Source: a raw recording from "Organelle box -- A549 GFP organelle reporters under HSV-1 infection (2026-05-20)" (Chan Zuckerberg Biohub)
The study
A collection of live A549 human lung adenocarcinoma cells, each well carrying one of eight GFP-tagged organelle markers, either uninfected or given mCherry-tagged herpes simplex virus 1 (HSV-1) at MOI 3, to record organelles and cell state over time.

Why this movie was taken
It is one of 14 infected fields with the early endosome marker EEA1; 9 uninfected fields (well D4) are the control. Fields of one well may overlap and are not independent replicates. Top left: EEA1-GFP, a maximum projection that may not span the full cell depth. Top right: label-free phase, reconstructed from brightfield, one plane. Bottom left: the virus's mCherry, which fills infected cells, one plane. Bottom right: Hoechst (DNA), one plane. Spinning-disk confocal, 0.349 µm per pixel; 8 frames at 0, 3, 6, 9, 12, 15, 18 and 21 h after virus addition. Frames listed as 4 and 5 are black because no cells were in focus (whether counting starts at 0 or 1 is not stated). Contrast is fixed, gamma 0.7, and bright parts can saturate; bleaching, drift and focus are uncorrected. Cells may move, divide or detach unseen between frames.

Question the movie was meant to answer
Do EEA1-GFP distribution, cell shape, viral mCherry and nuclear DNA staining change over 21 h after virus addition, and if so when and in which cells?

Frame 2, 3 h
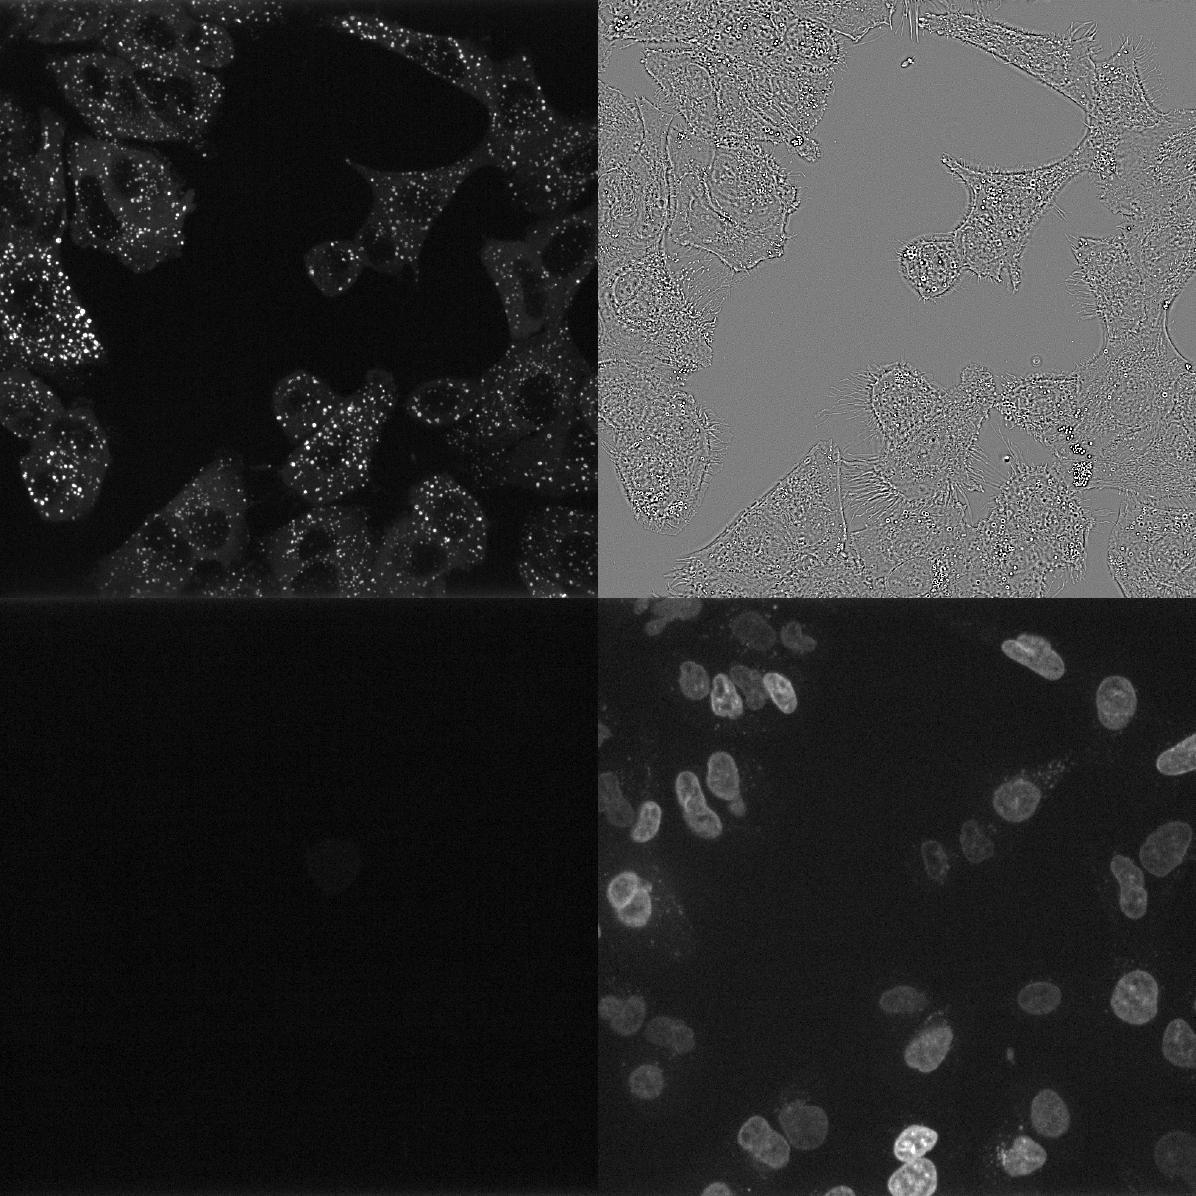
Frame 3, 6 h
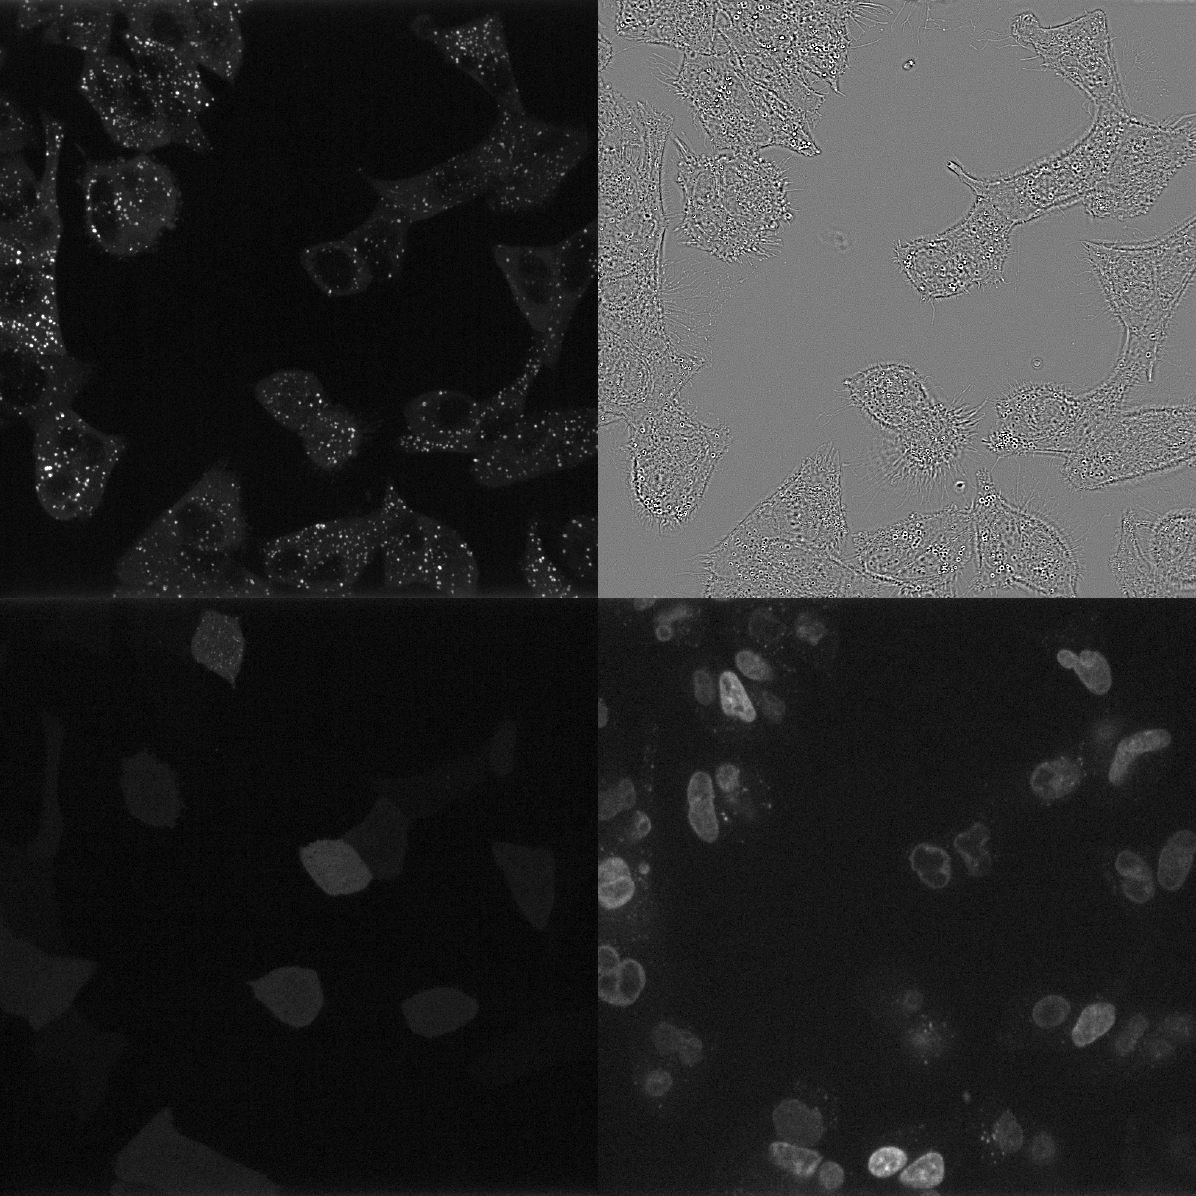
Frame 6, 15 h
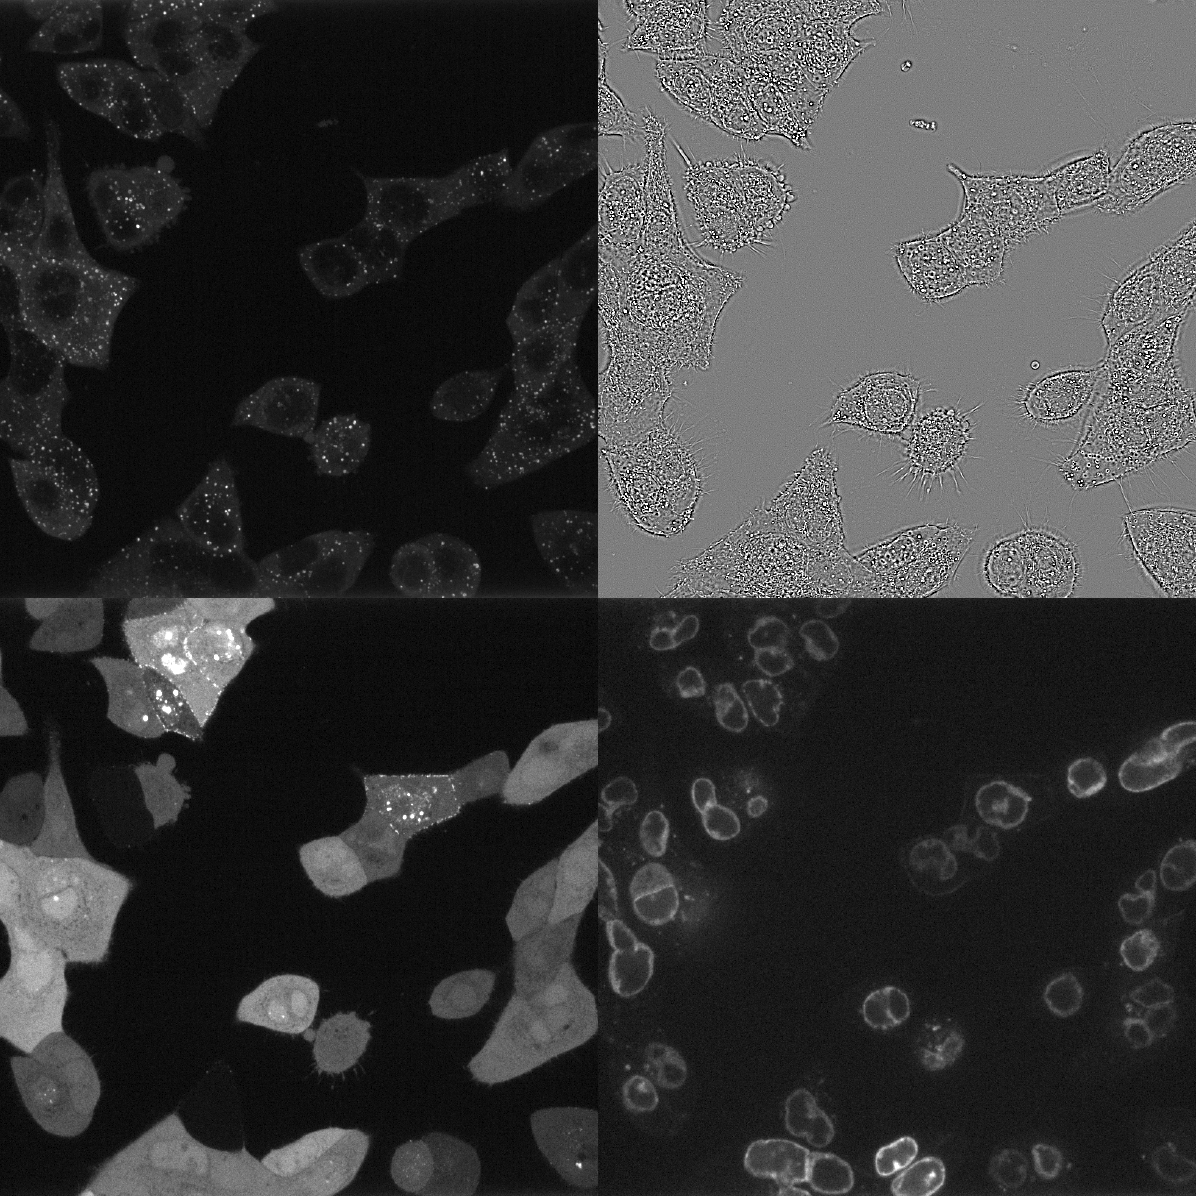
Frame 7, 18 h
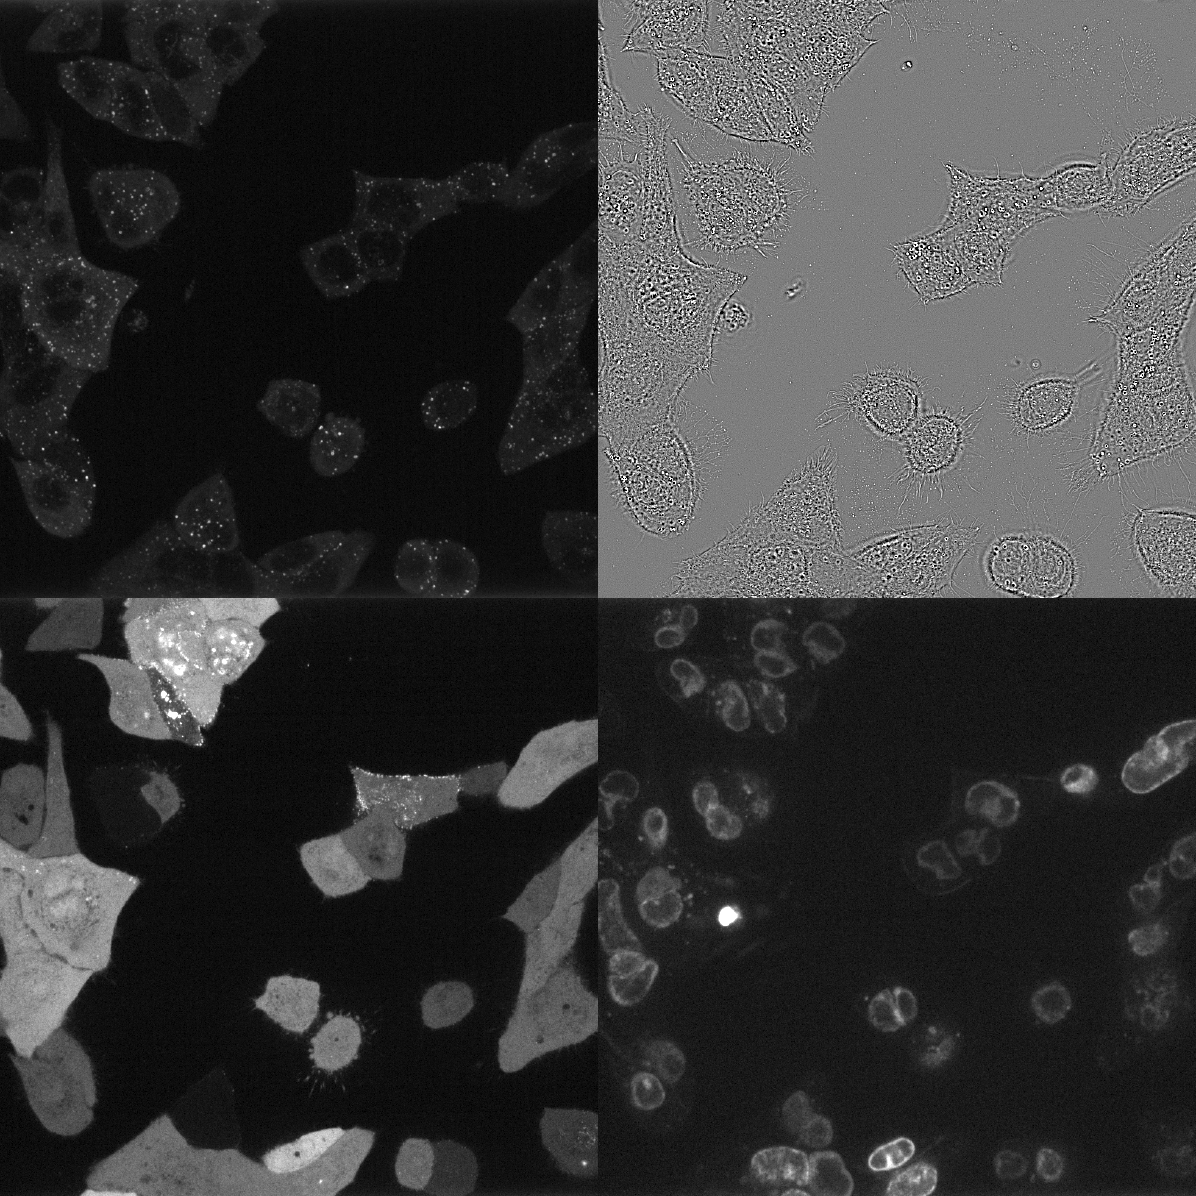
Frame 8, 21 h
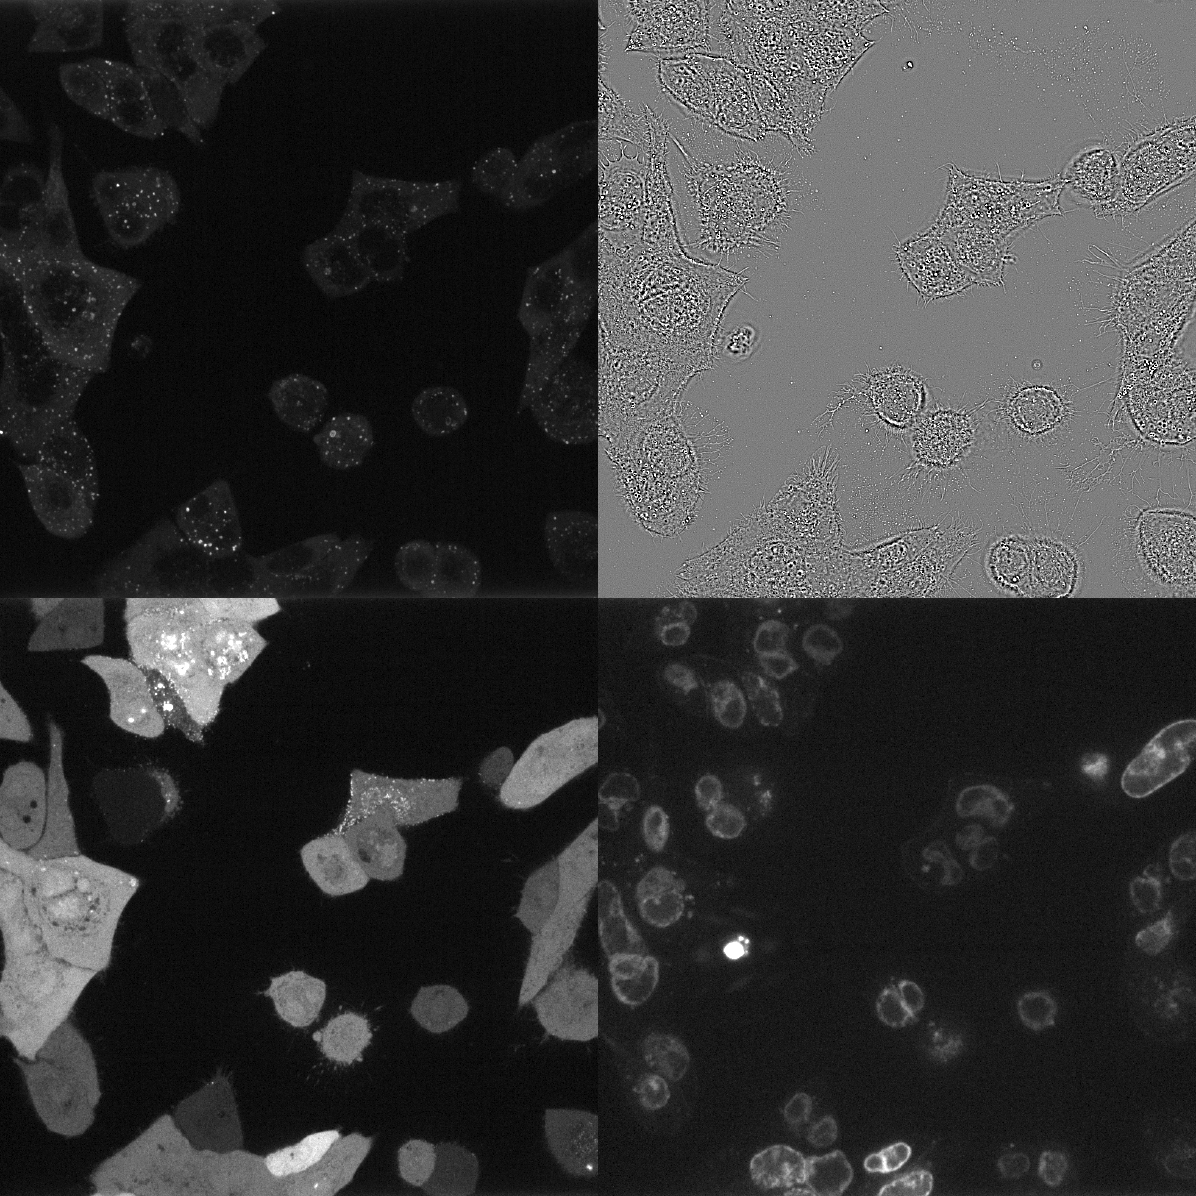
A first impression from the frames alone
Nuclei remodelled like infected ones, with almost no viral reporter and with early endosomes preserved. Seen: at 15 h both cells carry only a trace of mCherry, yet their Hoechst is a rim around a darker interior, as in bright neighbours. Both keep EEA1 puncta at about twice the field density to 21 h, and the bottom cell gains only a weak signal. Known: HSV-1 replication compartments push host chromatin to the envelope. Inference: either nuclear takeover and reporter output are uncoupled (silenced or lost reporter, host-restricted translation, delayed or abortive infection), or rims can form without productive infection. Retained endosomes suggest that EEA1 loss follows cytoplasmic viral expression more than nuclear remodelling, although one strongly positive cell also keeps puncta.

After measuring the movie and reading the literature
Infected-looking nuclei in cells with dim viral reporter
In one herpes-infected field, three cells at 15 h had DNA pushed to the nuclear rim as in infected neighbours but little or no viral red signal; in two of them the signal was still rising, so late or slow infection is the likeliest, though unproven, reason.

The deciding tests cannot be run: there is no viral DNA or replication-protein label, no Hoechst stack, and the 9-12 h frames are black. What follows is a description of three cells with a likely cause.

In lytic HSV-1 infection, growing replication compartments push host chromatin to the nuclear envelope (PMC6832731). At 15 h, 3 of 3 reporter-poor cells in this field have such rims: 3.3-3.5 in the left cell, 2.46 in the bottom cell and 2.1-2.3 in a third that the reader missed. No uninfected measurement exceeds 1.75 (739 measurements), although one nucleus at 0 h in an infected well reaches 1.91. Rims weaken across the whole field at 18-21 h, as a shift of the single optical slice could produce, and are largely gone in the third cell.

The reporter is dim, not absent, in 2 of 3. The bottom cell goes from +8 to +68 above background between 15 and 21 h and the left cell from +13 to +22; the third shows at most +2. Late or slow infection fits best (about 60%, inference), and hours of difference in onset are published (PMC5671993). Two results count against it. At 6 h only 4 of 33 nuclei with comparably weak reporter have a rim, though in another focal plane. And the one other late field does not clearly repeat the pattern: 1 of 5 reporter-poor nuclei has a rim at 12 h and none later. Restricted infection remains possible for the left cell, but published abortive infections stop before replication compartments form (PMC6570482).

The endosome claim is half right. Total puncta density is near that of mCherry-positive areas; only bright puncta are enriched, 1.9-5.9 fold. From 0 to 21 h the left and bottom cells keep about 60% of their bright puncta density while the field keeps 17%, but the third cell, with least reporter, keeps 7%. So 2 of 3 retain them. Total puncta in the two are about half to two-thirds of control density. GFP is a maximum projection, so rounding can raise apparent density, and some strongly mCherry-positive cells keep bright puncta too.

Across cells at 6 h, bright puncta fall with reporter (rho about -0.6 in two fields) rather than rim, as the reader proposed. At 15-21 h the main movie shows neither relation, and in the other field at 15 h puncta follow the rim. Whether EEA1 loss follows cytoplasmic viral expression is unsettled.

What is left as new is small: three cells in one field combining known chromatin change with known asynchrony, plus kept bright endosomes in two.

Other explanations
(1) Reporter-restricted or abortive infection with nuclear takeover (about 20%). For: L dim for at least 6 h; T rimmed at 15 h without clear reporter; rims are uncommon at this reporter level at 6 h (4 of 33). Against: B turns on; T's rim fades to 1.05; published abortively infected cells stop before replication compartments (PMC6570482). 
(2) Single-slice focus, or stress without infection (about 12% for L and B, higher for T). For: all rims vary with frame and 15 h is the clearest; 2 of 118 nuclei at 0 h pass 1.5, one reaching 1.91. Against: L, B and T exceed 2.1 at 15 h while 0 of 739 control measurements exceed 1.75. 
(3) For puncta only: rounding in a maximum projection, or differing EEA1-GFP. For: C4_3 bright puncta correlate with GFP level at 15-21 h (rho 0.45, 0.59, 0.40); a strongly positive cell also keeps them (2.75 at 21 h, mCherry 337). Against: L and B match the field in median GFP. L also began above the field (4.95 against 3.31). 
(4) mCherry bleed from neighbours: may contribute to L and fully explain T; cannot explain B's rise to +68 filling the cell evenly.

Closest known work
Nearest opened: PMC6832731 (passages): live cells, chromatin moves to the nuclear periphery as the replication compartment enlarges. Same nuclear change; no dim cytoplasmic reporter, no EEA1. 
PMC5671993 (opened, passages): mCherry HSV-1 at MOI 5 with Hoechst; onset differs by more than 3 h. Same asynchrony; Vero cells, to 10-12 h, no rim or endosome score in the passages read. 
PMC6570482 (opened, passages): variable single-cell infection; abortive cells stop before replication compartments. 
PMC7948757 (opened, passages): early endosomes gather near the nucleus in stages 2-3 and respread in stage 4; relocation, not loss of EEA1 puncta. 
PMC10374626 (opened, passages): panel includes EEA1; no such cells in the passages read. 
PMC5378911, PMC5473834, PMC8673650: abstracts only, chromatin marginalisation. 
Left as new: three A549 cells in one field joining a 15 h rim with dim reporter, two keeping bright EEA1 puncta.

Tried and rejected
Puncta threshold 12 was not discriminating; thresholds 25 and 100 find none on empty background. B's automatic mask failed (1.02); hand-set mask used. Rim against reporter across late infected cells, main movie: no relation (rho -0.13, -0.01, 0.24). The C4_3 round cell was first taken as a parallel for rim-before-reporter; its rim is under 1.5 and gone when reporter appears, so it supports only late onset and kept puncta. Division or lobing of B's nucleus between 6 and 15 h cannot be told. L's 6 h reporter box overlaps its bright partner and was not used. A check failed on syntax and was rerun as 36. Random discs overlap, so their fractions are descriptive.

